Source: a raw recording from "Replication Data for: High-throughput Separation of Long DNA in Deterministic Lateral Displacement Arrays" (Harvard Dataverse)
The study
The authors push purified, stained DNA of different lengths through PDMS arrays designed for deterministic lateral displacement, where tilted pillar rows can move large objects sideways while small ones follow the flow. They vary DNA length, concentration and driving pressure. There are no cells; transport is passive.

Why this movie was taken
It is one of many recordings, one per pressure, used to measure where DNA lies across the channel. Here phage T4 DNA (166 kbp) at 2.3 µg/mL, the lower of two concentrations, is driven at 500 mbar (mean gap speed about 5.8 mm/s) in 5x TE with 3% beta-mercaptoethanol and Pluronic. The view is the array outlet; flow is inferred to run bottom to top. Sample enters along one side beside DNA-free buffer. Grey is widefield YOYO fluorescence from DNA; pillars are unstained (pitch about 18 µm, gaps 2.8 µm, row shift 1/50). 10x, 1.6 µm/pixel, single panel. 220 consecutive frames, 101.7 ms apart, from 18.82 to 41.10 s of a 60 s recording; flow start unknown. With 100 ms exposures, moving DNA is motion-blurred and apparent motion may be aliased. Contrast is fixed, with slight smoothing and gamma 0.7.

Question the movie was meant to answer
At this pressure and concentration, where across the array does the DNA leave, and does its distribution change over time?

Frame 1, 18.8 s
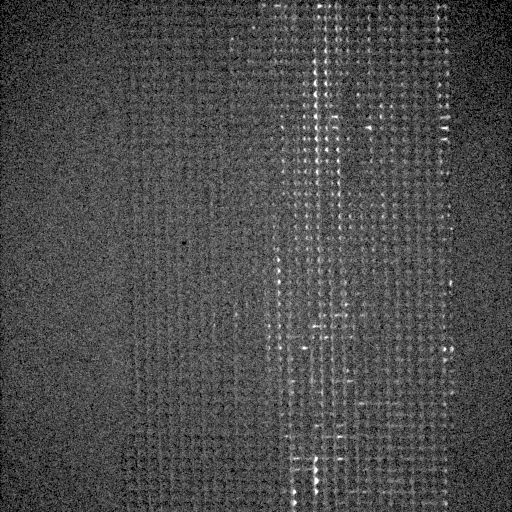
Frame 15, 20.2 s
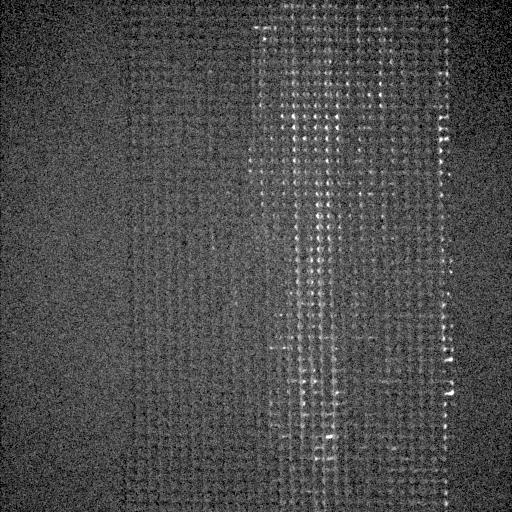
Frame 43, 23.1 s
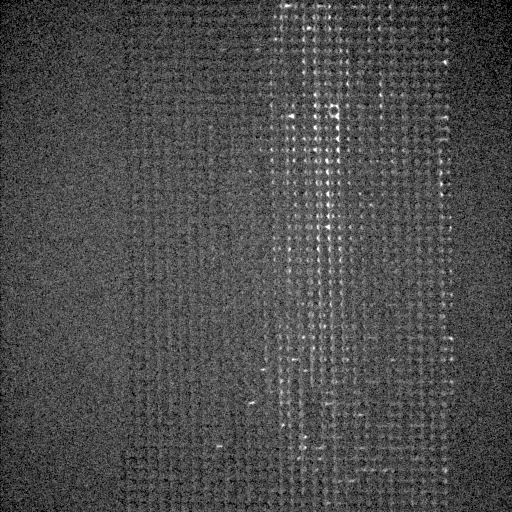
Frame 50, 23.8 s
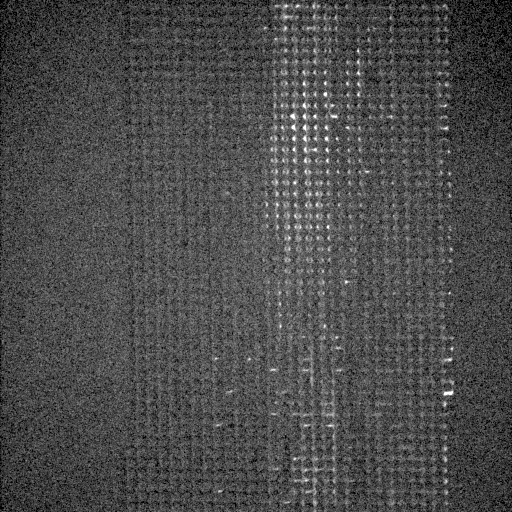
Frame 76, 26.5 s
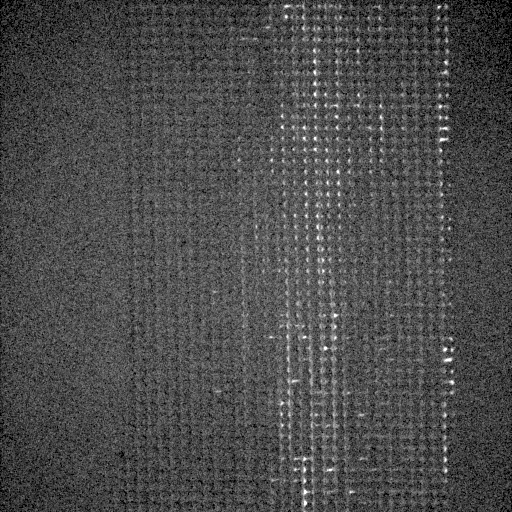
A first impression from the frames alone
The fixed boundary sites may mark where the edge lane hands DNA to a newly opened lane at the wall, and the cross-flow zone in the band begins nearby. Seen: the bright edge lane leans toward the buffer with the pillar columns. At the fixed sites (clear at 20.7, 22.0, 25.7, 30.2 and 37.8 s) it appears to step outward by about a lane, with short cross-flow bars joining the two positions. Cross-flow dashes in the band and the weak tail are concentrated in roughly these rows and farther upstream, then almost vanish in mid-view. Established: tilted columns between straight walls must end and restart at the wall about once per row-shift period, here 50 rows, and wall layout is known to disturb flow in displacement arrays. Inference: wall-driven lateral flow, not only sticking, may light these sites and help set where DNA crosses lanes. The view spans about 46 rows, so dashes in the last few rows could belong to the next period.

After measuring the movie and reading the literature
Wall DNA hot spots near one lane restart
In one chip position, DNA keeps a few wall gaps bright just downstream of where the tilted pillar pattern restarts, but it does not step outward there, no such spots appear at the restart in three other movies, and the sideways dashes across the array do not behave as if the wall drove them.

Tests that would decide this proposal, namely lateral velocity, the layout, a repeat over 50 rows, and shifting the chip under the lens, could not be run. Of those that could, most went against it.

In a tilted array between straight walls, a new lane must open at the wall about once per period. The first reader proposed that the fixed bright wall spots mark DNA moving into such a lane, and that wall-driven cross-flow starts the sideways dashes in the band nearby.

The geometry is right. Both walls restart at y≈447, and 5 of the next 10 wall rows are bright in 84-98% of 220 frames. At 100 mbar 2 of the same 10 rows are bright, in about a third of frames. They are visible in single frames, so averaging did not make them.

The hand-over is not seen. The inner lane stays bright at every row, while the outer lane drops from 118-156 to about 25 just past the spots. It catches up only 28 rows after the restart, where a second group of bars has no restart beside it. Three movies that show another restart have no hot spot in 0 of 46 wall rows each, with a measure that flags 7 rows in the main movie. They differ in concentration and buffer, so this weakens, but does not exclude, a restart effect. I first read the spots as places where DNA is held, but bright runs are no longer than chance gives and dim outer rows show stronger persistence. A local wall-gap or surface condition, perhaps favoured by the new lane, is the safest description; its mechanism is untested.

The dashes do follow rows: 1.7-6.7 events per 1000 samples in mid-view against 54-115 upstream. But they return downstream, do not change across the restart, and fall toward that wall in both low-concentration movies, possibly because little long DNA travels there. All five movies have a mid-view minimum. Its distance from the restart differs between views (19-21 against 11-15 rows), but column-to-column spread makes this a weak test. Oblique viewing or lighting of tall pillars is the leading cause at about 45%: pillar shading reverses in mid-field in 8 of 8 strips of the two low-concentration movies. The same check gave no stable support in the other three, and the crossings do not coincide with the minima, so real changes in gap or shear remain possible.

The paper describes DNA held between rows and stretched across the flow, probably what each dash is; I found nothing there on wall spots. Sidewall disturbance and edge clogging are already known (PMC7770818; PMC11506467). What is left is a small observation: DNA-bright wall gaps after one restart, in 2 of 5 movies.

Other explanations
Wall-driven cross-flow sets the dash zones, as proposed: about 15%. For: restart lies where predicted, onset nearby. Against: no change at the restart, rate falls toward that wall in 2 of 2 low-concentration movies, return at the far end. The pooled minimum lies 19-21 rows past the restart in two movies and 11-15 in three, but column-to-column spread in main is about 13 rows, so this distance test is weak.
Real row-dependent change in gap, shear or DNA orientation from chip bending or moulding: about 30% for the dash zones. For: dashes are probably real stretched DNA. Against: no independent measure of gap or shear.
Hand-over of the edge lane at the sites: under 10%. Against: inner lane persists and outer lane dims just past the sites.
Gradual once-per-period crossing of small DNA (zigzag mode) as the reason the outer lane fills at all: about 15%. For: the outer lane exists only past the restart. Against: filling is uneven and jumps at y=139.
Averaging or processing artefact for the sites: under 5%. For: the profiles are time means. Against: sites are visible in single frames and absent from neighbouring rows.

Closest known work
Nearest: PMC7770818 (opened, passages), review with a 'Sidewall effect' section: tilted arrays against straight walls disrupt flow near the wall, critical size varies periodically, and Inglis' correction scales the edge gap with the square root of row number. Same: restart geometry and periodic wall effect. Different: models and particles, no DNA hot spots. If this device used that rule (unknown), the gap 5-10 rows after the restart would be about 0.9-1.25 µm (inference). What is left as new: only the sighting of DNA-bright wall gaps after one restart.
PMC11506467 (opened): boundary correction reduces clogging. Same: particles blocked at uncorrected edges. Different: cells, 50 µm gaps.
PMC9611613 (opened, source): DNA stretched across the flow and held between rows. Same: likely nature of the dashes. Different: not mapped against row or wall.
PMC5430964 (abstract only): transient DNA attachment to posts; no restart.

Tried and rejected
A first straight-line lattice gave misleading bar maps and was replaced by a curved one, rms 0.3-0.6 px. Bar/node variance ratio rejected: node variance is near zero in the lower right. The first relief measure gave reversed sign at 100 mbar x 200-235 and apparent crossings at 10 and 50 mbar; a gradient-based check on time halves did not reproduce the latter, so the cross-mounting relief argument is dropped. Site-specific holding from autocorrelation failed against a frame-independence null and ordinary outer rows; at sites bright in nearly every frame that null has little power. Outer position upstream of y 447 is a forced search, not a lane. Projection and excerpting: mean images did not create the sites (visible in single frames), but each 100 ms frame merges many passages, so a bar may be several molecules; onset and build-up before this 22 s excerpt are unknown; fixed 8-bit contrast with gamma 0.7 makes intensities non-linear.

